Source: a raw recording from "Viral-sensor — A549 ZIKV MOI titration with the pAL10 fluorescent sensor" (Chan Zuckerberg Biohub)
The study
Live A549 human lung adenocarcinoma cells carrying a fluorescent Zika-virus sensor were filmed on a Dragonfly confocal, in an uninfected control well and in wells given Zika virus at MOI 0.2, 1 or 5 (16 fields per condition).

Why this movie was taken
It is one of 16 fields of the MOI 1 well, part of a viral-sensor timelapse collection, and was not chosen for what it shows. Left panel: sensor fluorescence (white). From general knowledge, not the record, such sensors are anchored in the endoplasmic reticulum and move into the nucleus once the viral protease cuts them. Right panel: label-free phase of the same field, one plane. 0.412 µm per pixel; 100 frames, 30 min apart, 0 to 49.5 h after the first frame; time since infection is not recorded. Fluorescence is a projection that may not span the cells' depth, shown at gamma 0.7 and fixed contrast; the brightest parts can saturate. Bleaching, drift and focus are uncorrected. Fields of one well may overlap.

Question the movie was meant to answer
Does the sensor's location or brightness change in cells given Zika virus at MOI 1, in which cells and when, and does cell appearance change?

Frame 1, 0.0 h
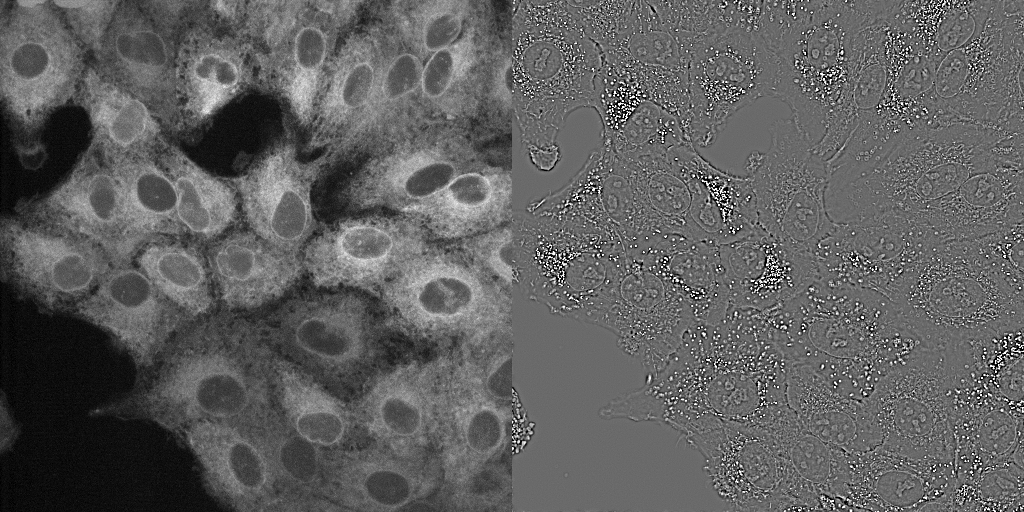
These A549 lung epithelial cells hold almost all of their sensor on the endoplasmic reticulum. The signal forms a fine mesh through the cytoplasm and a bright rim around most nuclei, as expected because the nuclear envelope is continuous with the ER, while nuclear interiors are mostly darker. In other work, Zika virus translates its polyprotein at the ER and remodels those membranes into replication compartments; the NS2B-NS3 protease cuts the polyprotein on the cytosolic side. A sensor of this type would be cut there too, freeing its fluorescent part to enter the nucleus, so a filling nucleus would report protease activity rather than virus entry itself.

The cells look healthy: they are spread in a sheet with a few open gaps, and phase shows intact nuclei with nucleoli and refractile granules around them, probably lipid droplets and other vesicles. Sensor level differs between cells, probably through unequal expression. Nuclear signal also varies: some nuclei are dark, while others, including several lobed or indented ones, are greyer. ER above or below the nucleus could add that haze in the projection, so it is not yet evidence of cleavage. The exception is a pair of smooth, evenly filled bodies just inside the upper-left edge, brighter than the cytoplasm below them; they are too cut off to identify, but could be nuclei that already hold freed sensor. In every other cell, infection is either absent or not yet producing detectable protease activity.

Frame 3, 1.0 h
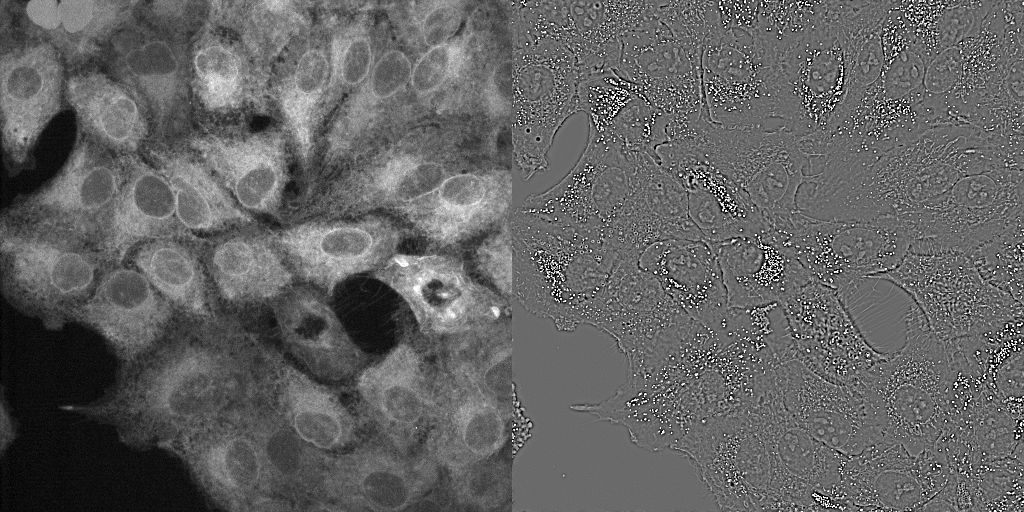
Two neighbouring cells have entered mitosis. Both had intact nuclei half an hour ago; now their envelope rims are gone, and ragged dark areas mark where condensed chromosomes probably exclude the ER, with no clear nucleolated nuclei left in phase. Both have contracted, opening a gap crossed by fine strands, probably retraction fibres still attached to the substrate. The sensor's redistribution and brightening in one of them therefore fits mitotic ER reorganisation and cell thickening, not cleavage. Elsewhere, spreading cells have nearly closed the upper gap.

The two evenly filled bodies at the upper-left edge have moved into view. They are smooth, rimless and brighter than the cytoplasm around them, and they lie side by side, so they are probably paired nuclei or lobes of one. That makes them a candidate for sensor cleavage, though infection remains unproven. Many other nuclei look greyer together, but a focus shift could explain that, and most keep their ER rims.

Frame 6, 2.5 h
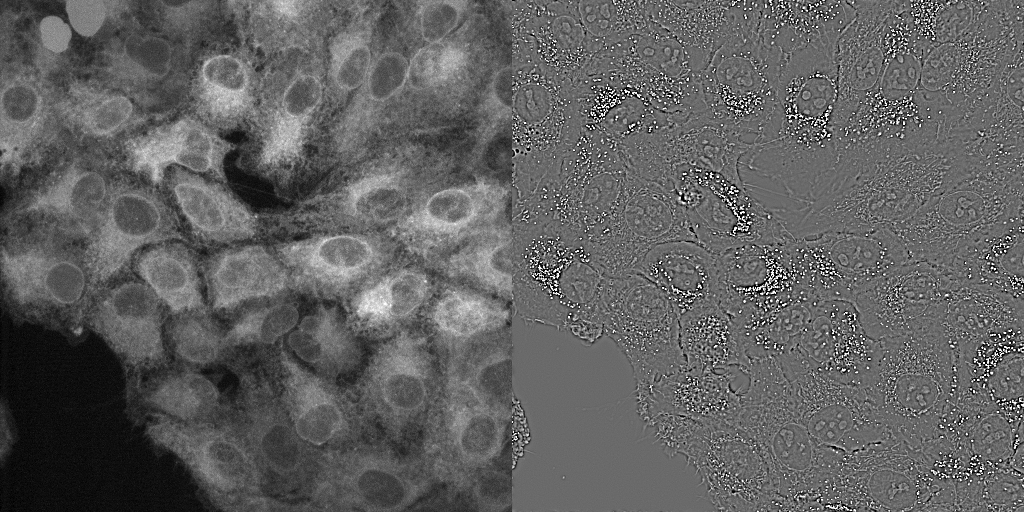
Both mitotic cells have divided, confirming the earlier reading. By 1.5 h each had split into two compact bodies, and by 2.0 h envelope rims were returning. The daughters have now spread and closed the gap between them, with nuclei again rimmed and mostly darker than the nearby ER, so the sensor has stayed largely membrane-bound through division. The intense patch beside one daughter nucleus is probably crowded ER in a thick, still-spreading cell. One dimmer daughter has a deeply lobed nucleus, perhaps from uneven envelope reassembly.

A third cell, at the free edge, withdrew its spike-like process and rounded, with an ER-free centre at 2.0 h; two small bodies now suggest it divided too. A neighbour farther up has pulled away, opening a gap crossed by thin strands.

The two filled upper-left bodies have moved apart but remain smooth and brighter than their cytoplasm, strengthening the paired-nuclei reading. They remain the only clear cleavage candidate; no other cell has joined them.

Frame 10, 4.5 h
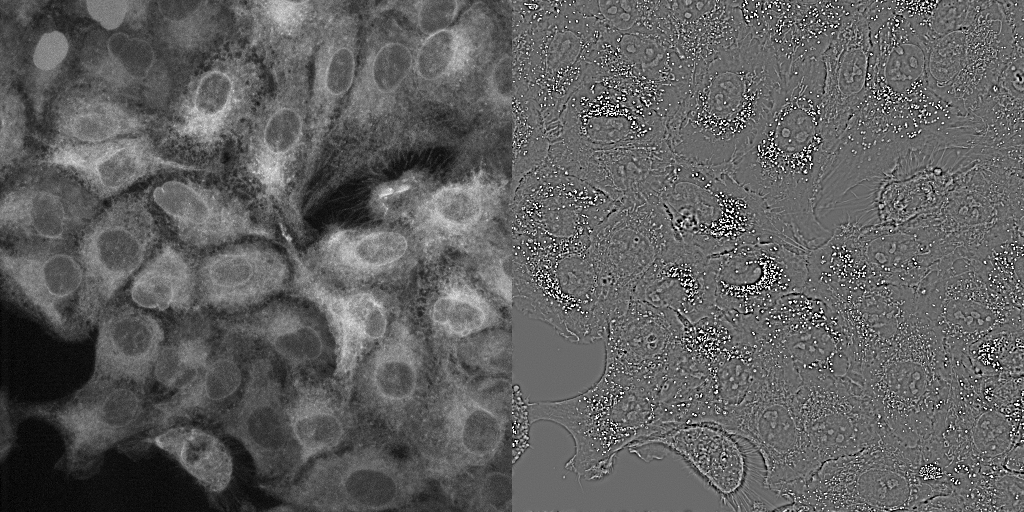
Three more cells have entered mitosis. Beside the upper gap, which had nearly closed, a long, spread cell still had a rimmed nucleus at 3.5 h. By 4.0 h its nucleus had given way to irregular ER-free patches, and by 4.5 h it had rounded, reopening the gap across fine, probably retraction fibres. At the lower free edge, another cell kept an intact nucleus until 4.0 h, then rounded around a ragged ER-poor centre. A third, cut by the right edge, showed a dark, chromosome-like centre inside bright ER at 4.0 h. Their sensor changes fit mitotic ER reorganisation, not cleavage.

The earlier daughter's intense patch has faded as that cell stretched out, supporting crowded ER in a thick cell. Many nuclei looked darker at 4.0 h and greyer again at 4.5 h, so this reversible haze is probably focus, not accumulating sensor.

The two filled upper-left bodies are now much farther apart, and one has its own narrow cytoplasm. They are therefore probably nuclei of separate neighbouring cells, perhaps sisters. No new nucleus has clearly filled.

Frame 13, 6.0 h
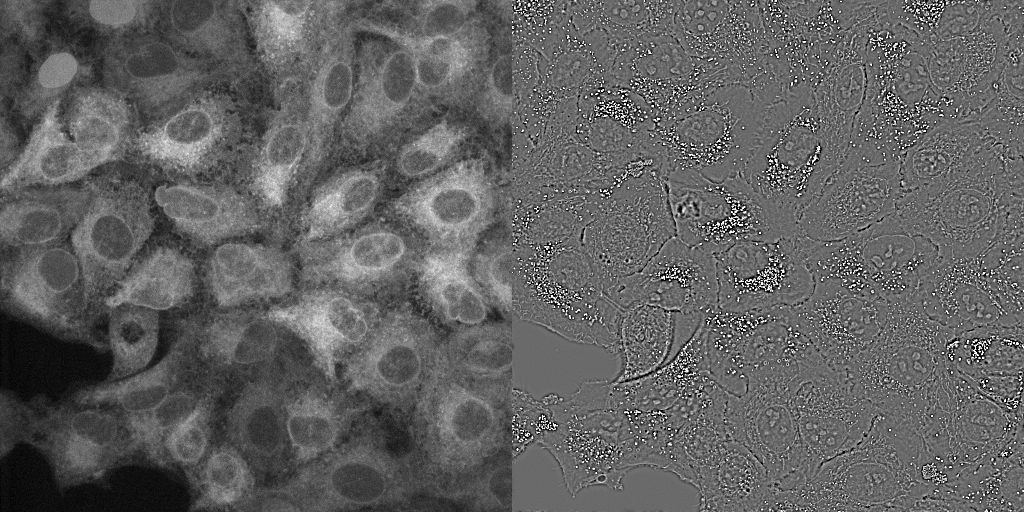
Division continues, and the sensor follows each cycle back onto the ER. The mitotic cell beside the upper gap had split into two daughters by 5.0 h, each with a small, greyish nucleus. By 5.5 h those nuclei had clear rims and interiors darker than the nearby ER, and the spreading daughters had largely closed the gap. The brief greyness is probably ER over and under the nucleus in still-thick cells. The cell at the lower free edge also divided by 5.0 h, and its daughters now have small rimmed nuclei. Together these support mitosis rather than cleavage.

At the left free edge, another cell has entered mitosis. Its nuclear rim was clear at 5.0 h and indistinct at 5.5 h; the cell has now contracted around a small ER-free centre, where condensed chromosomes probably lie.

The two upper-left nuclei remain evenly filled and brighter than their cytoplasm, but no other nucleus has joined them. Their signal therefore predates the movie and could come from early cleavage or from sensor already in soluble form; these frames cannot separate the two.

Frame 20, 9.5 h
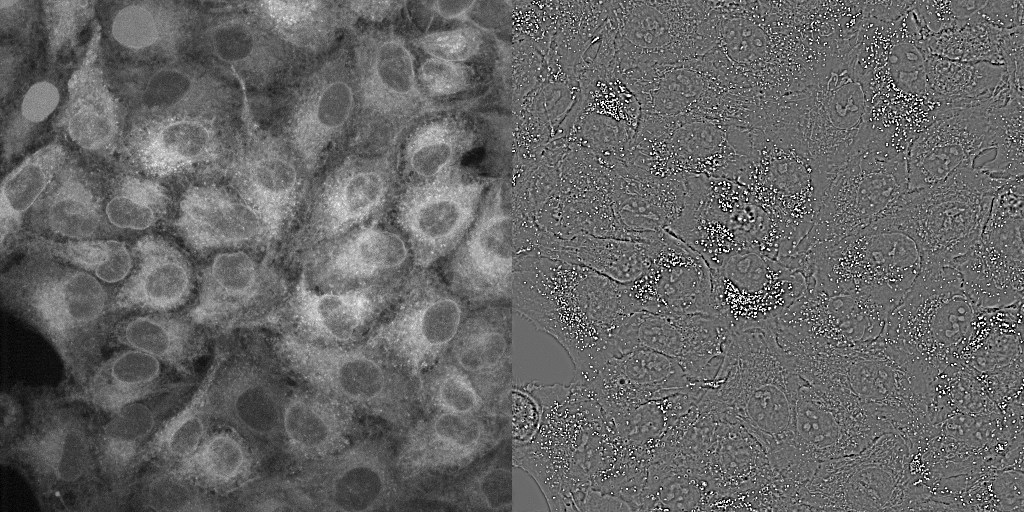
The sheet is still proliferating, and the sensor returns to the ER after each division. The mitotic cell at the left free edge had split by 6.5 h. At that time its upper neighbour, rimmed at 6.0 h, was rounded around a ragged ER-free centre, and it had divided by 7.0 h. A lower-right cell rounded by 7.0 h on fine, probably retraction fibres and had given two daughters by 8.5 h. An upper-right cell was mitotic at 8.5 h and split by 9.0 h. Older daughter pairs now have clear envelope rims around nuclei no brighter than their ER, so these cells show no sign of sustained cleavage.

Cells at the left free edge have advanced and narrowed the gap, probably by spreading and crowding from new daughters.

The two upper-left nuclei remain filled, and neither cell has divided. No other nucleus has joined them over 3.5 h, so this field shows no spreading protease activity yet, though infection below the sensor's detection limit remains possible.

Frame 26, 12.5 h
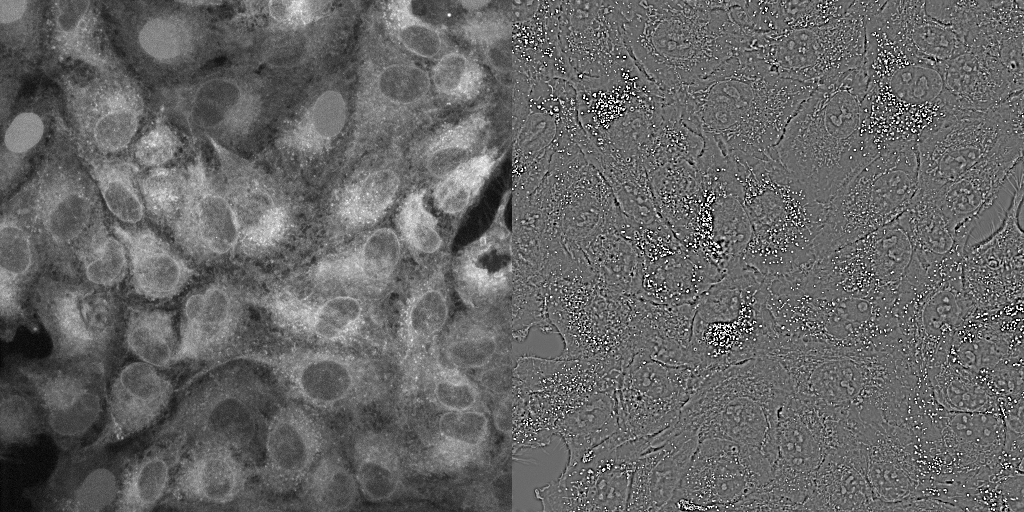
Two interphase cells have begun moving sensor into their nuclei, the first fillings the movie has caught happening. In the upper middle of the sheet, a nucleus was rimmed and darker than the nearby ER at 9.5 h. It drew level with its surroundings by 11.0 h and is about a third brighter by 12.5 h, smoothly filled and with no distinct rim. In a dimmer cell at the lower-left edge, the nucleus loses its rim by 11.5 h and stands about 1.5 times brighter than its surroundings by 12.5 h. Neighbouring nuclei stay rimmed and darker, arguing against focus, and phase still shows intact nuclei with nucleoli. This is probably protease cleavage freeing sensor to enter the nucleus, before visible damage. It makes cleavage more plausible for the two older filled nuclei, too.

Division continues alongside. A right-hand cell rounded at 10.0 h and had split by 10.5 h; its spreading daughters have re-formed rims. Two others divided by 12.5 h, and a right-edge cell now has a ragged ER-free centre, probably mitotic. A cell beside the left gap is losing its nuclear rim, so it is probably entering mitosis too.

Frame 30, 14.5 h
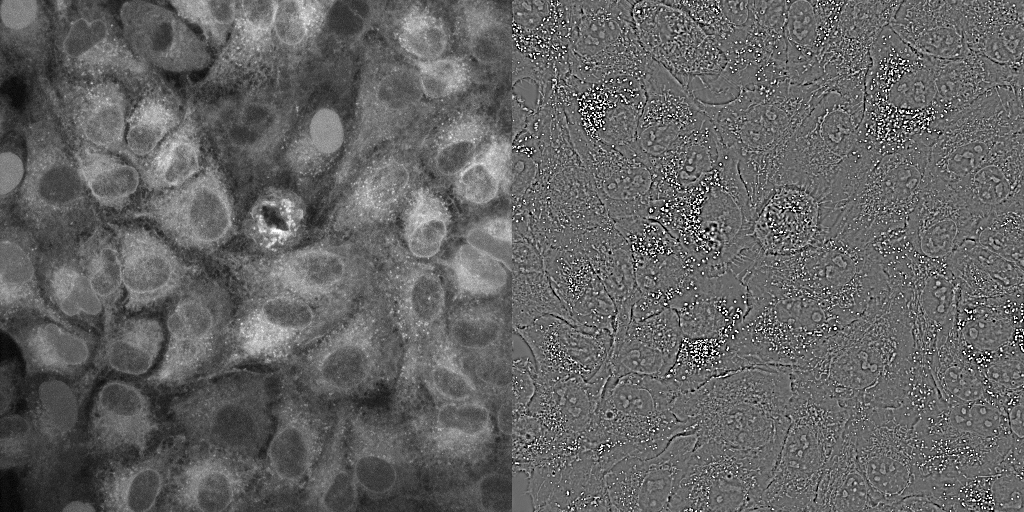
One of the two long-filled upper-left cells has probably entered mitosis, which tests where its sensor sits. Its nucleus was still smoothly filled at 14.0 h; by 14.5 h the cell has contracted, its cytoplasm is evenly brighter, and a small dark patch has replaced the filled nucleus. Envelope breakdown probably released soluble nuclear sensor into the cytoplasm, with condensed chromosomes excluding it. In contrast, a central cell, rimmed at 14.0 h, has rounded with its sensor in coarse, bright membrane clumps around an ER-free centre, as expected if still ER-anchored. This supports freed sensor in the first cell, but not viral protease specifically.

The upper-middle nucleus keeps gaining sensor and is now about twice as bright as its surroundings, so its change is sustained. A second dim lower-left nucleus has lost its rim and reached about 1.5 times its surroundings by 14.5 h. The mitotic right-edge cell had split by 13.0 h, and its spreading daughters have closed the gap; their nuclei already look smooth and faintly rimmed, though no brighter than their cytoplasm. The cell beside the left gap was mitotic at 13.0 h and had split by 13.5 h; its daughters' nuclei, rimmed or indistinct at 14.0 h, are now greying. Most other nuclei remain rimmed.

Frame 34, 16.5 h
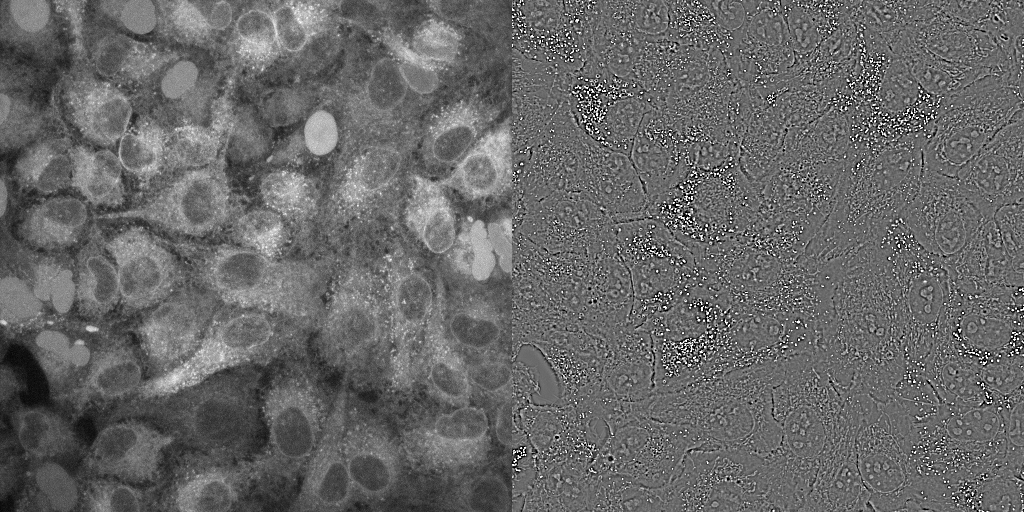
Sensor is now filling nuclei in several cells, and four of the new ones are freshly born daughters. At the left edge, three adjacent nuclei that were grey or still faintly rimmed at 14.5 h become smooth and brighter than their cytoplasm between 15.0 and 15.5 h. Two of them are the sister nuclei from the cell that divided beside the left gap by 13.5 h. At the right edge, the two daughters born by 13.0 h fill together by 15.5 h, and their nuclei become multilobed. Neighbouring nuclei keep dark interiors and rims, so focus alone is unlikely; protease cleavage is the probable cause. Because sisters fill in step, their mothers were probably already infected when they divided, although local spread could add to the cluster. Several filled nuclei are deeply indented; in other work, Zika builds a replication compartment at the nuclear edge (PMC13517270), which could press on them, but lobed nuclei were here from the start.

The upper-left filled cell has divided, and both daughters have evenly filled nuclei by 15.5 h. The released sensor was therefore re-imported, which supports its being soluble. By contrast, the central mitotic cell split by 15.0 h, and a left-hand cell, mitotic at 15.0 h, split by 15.5 h; their daughters regain ER rims, as expected for uncut sensor.

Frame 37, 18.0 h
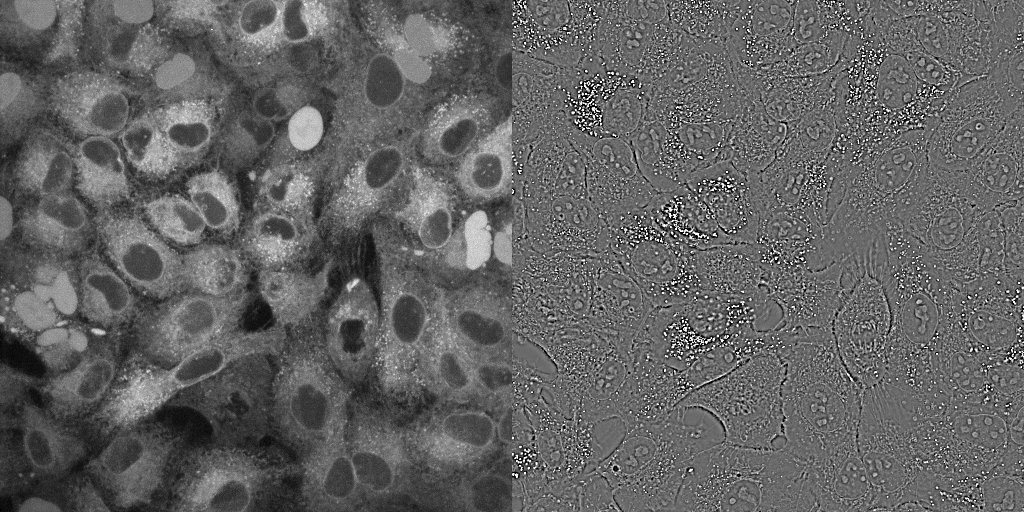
Probable cleavage appears in two more cells, again sisters. The lower of two adjacent upper-right nuclei is smooth and rimless by 16.5 h and the upper one by 17.5 h; both come from the cell that divided by 9.0 h, so cleavage became visible only about 8 h after their birth. Most rimmed nuclei darken together at 18.0 h, probably because focus now cuts through them with less overlying ER, while filled nuclei stay bright, so their sensor is truly inside. In the left cluster, a faint rounded cytoplasmic region now sits against each of the two deformed sister nuclei. It could be an organising centre of ER, Golgi and centrosome, or a viral replication compartment, which forms there in other work (PMC13517270).

Cells with uncut sensor keep dividing. A central cell withdrew its long process and rounded by 17.0 h, split by 17.5 h, and its daughters now have clear rims and dark nuclei. Its lower-right neighbour, rimmed at 17.0 h, was mitotic at 17.5 h and had probably divided by 18.0 h. Farther right, another cell has contracted around an ER-free centre on retraction fibres, and a dim cell below has lost its nuclear outline, so it is probably entering mitosis.

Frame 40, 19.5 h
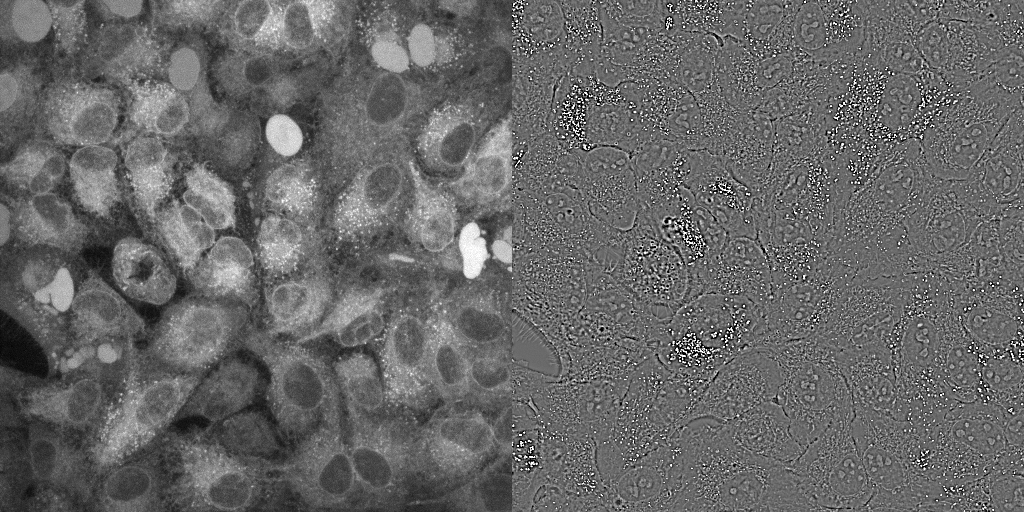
Cells that had already freed sensor now diverge. The two upper-right nuclei stay grey at 18.5 h, then become clearly brighter than their surroundings by 19.0 to 19.5 h, and one left-cluster nucleus also brightens, suggesting continued cleavage and import; that left nucleus looks smaller, so condensation could contribute. Its sister, two-lobed at 18.0 h, breaks into a row of separate sensor-filled bodies between 18.5 and 19.5 h, so this nucleus is probably fragmenting, which could precede apoptosis. The third filled nucleus there, at the left edge, enlarges at 19.0 h and has vanished by 19.5 h, leaving diffuse signal; envelope breakdown before mitosis or leakage could do this. Phase shows no blebbing yet. Rimmed nuclei grey together from 18.5 h but keep their rims, as a focus shift would produce, and no new nucleus has clearly filled.

Uncut-sensor cells keep dividing. The central-right mitotic cell contracted by 18.5 h, and two spreading daughters now occupy its place. The dim cell below did enter mitosis: it rounded at 18.5 h and had split by 19.0 h. A left-central cell, still with an intact nucleus at 19.0 h, has now rounded, with bright ER clumps around a ragged centre that probably holds its chromosomes.

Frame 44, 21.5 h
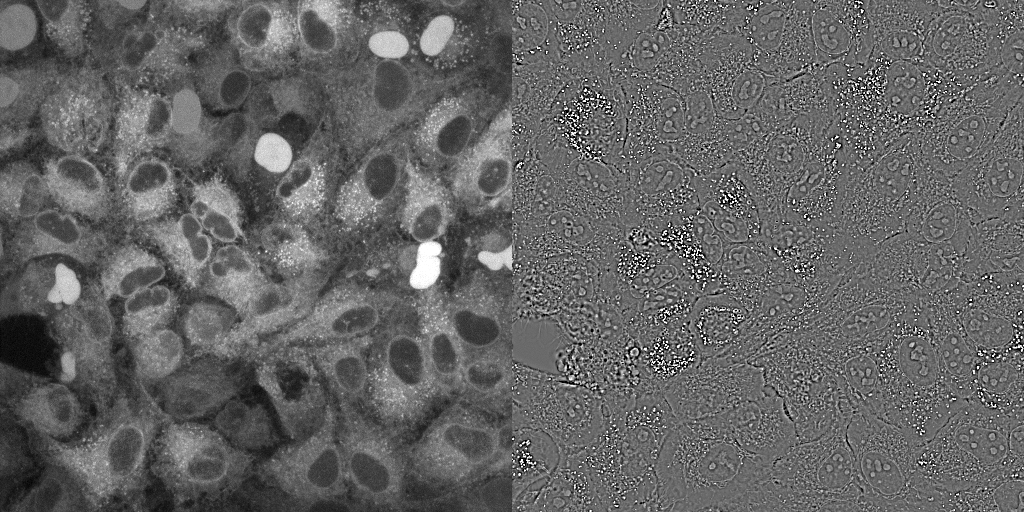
Two sensor-filled cells of the left cluster now take opposite courses. The fragmenting nucleus collapses into one compact, sensor-bright body by 20.5 h, and by 21.5 h phase shows coarse blebs there, so this cell is probably dying by apoptosis about 6 h after it filled. The left-edge cell whose nucleus had vanished rounds up by 20.5 h and appears as two rounded bodies at 21.0 h that are spreading at 21.5 h. It has therefore probably divided, with its soluble sensor diluted through the cytoplasm; refilled daughter nuclei would confirm this.

Rimmed nuclei darken together at 21.5 h, probably because focus now cuts through them, while established filled nuclei stay bright, so their sensor is inside. The brightest, right-hand nucleus has moved inward and is deeply constricted; small sensor-rich bodies beside it, first a single rod, have separated into several pieces of unknown origin. No new nucleus has clearly filled.

Cells with ER-bound sensor still divide. The left-central mitotic cell split by 20.0 h, and its daughters now have dark, rimmed nuclei. Its lower-right neighbour rounded around an ER-free centre at 21.0 h and has just divided into two compact, hazy cells. A lower-central cell, rimmed at 21.0 h, now has a ragged dark centre, probably mitotic chromosomes.

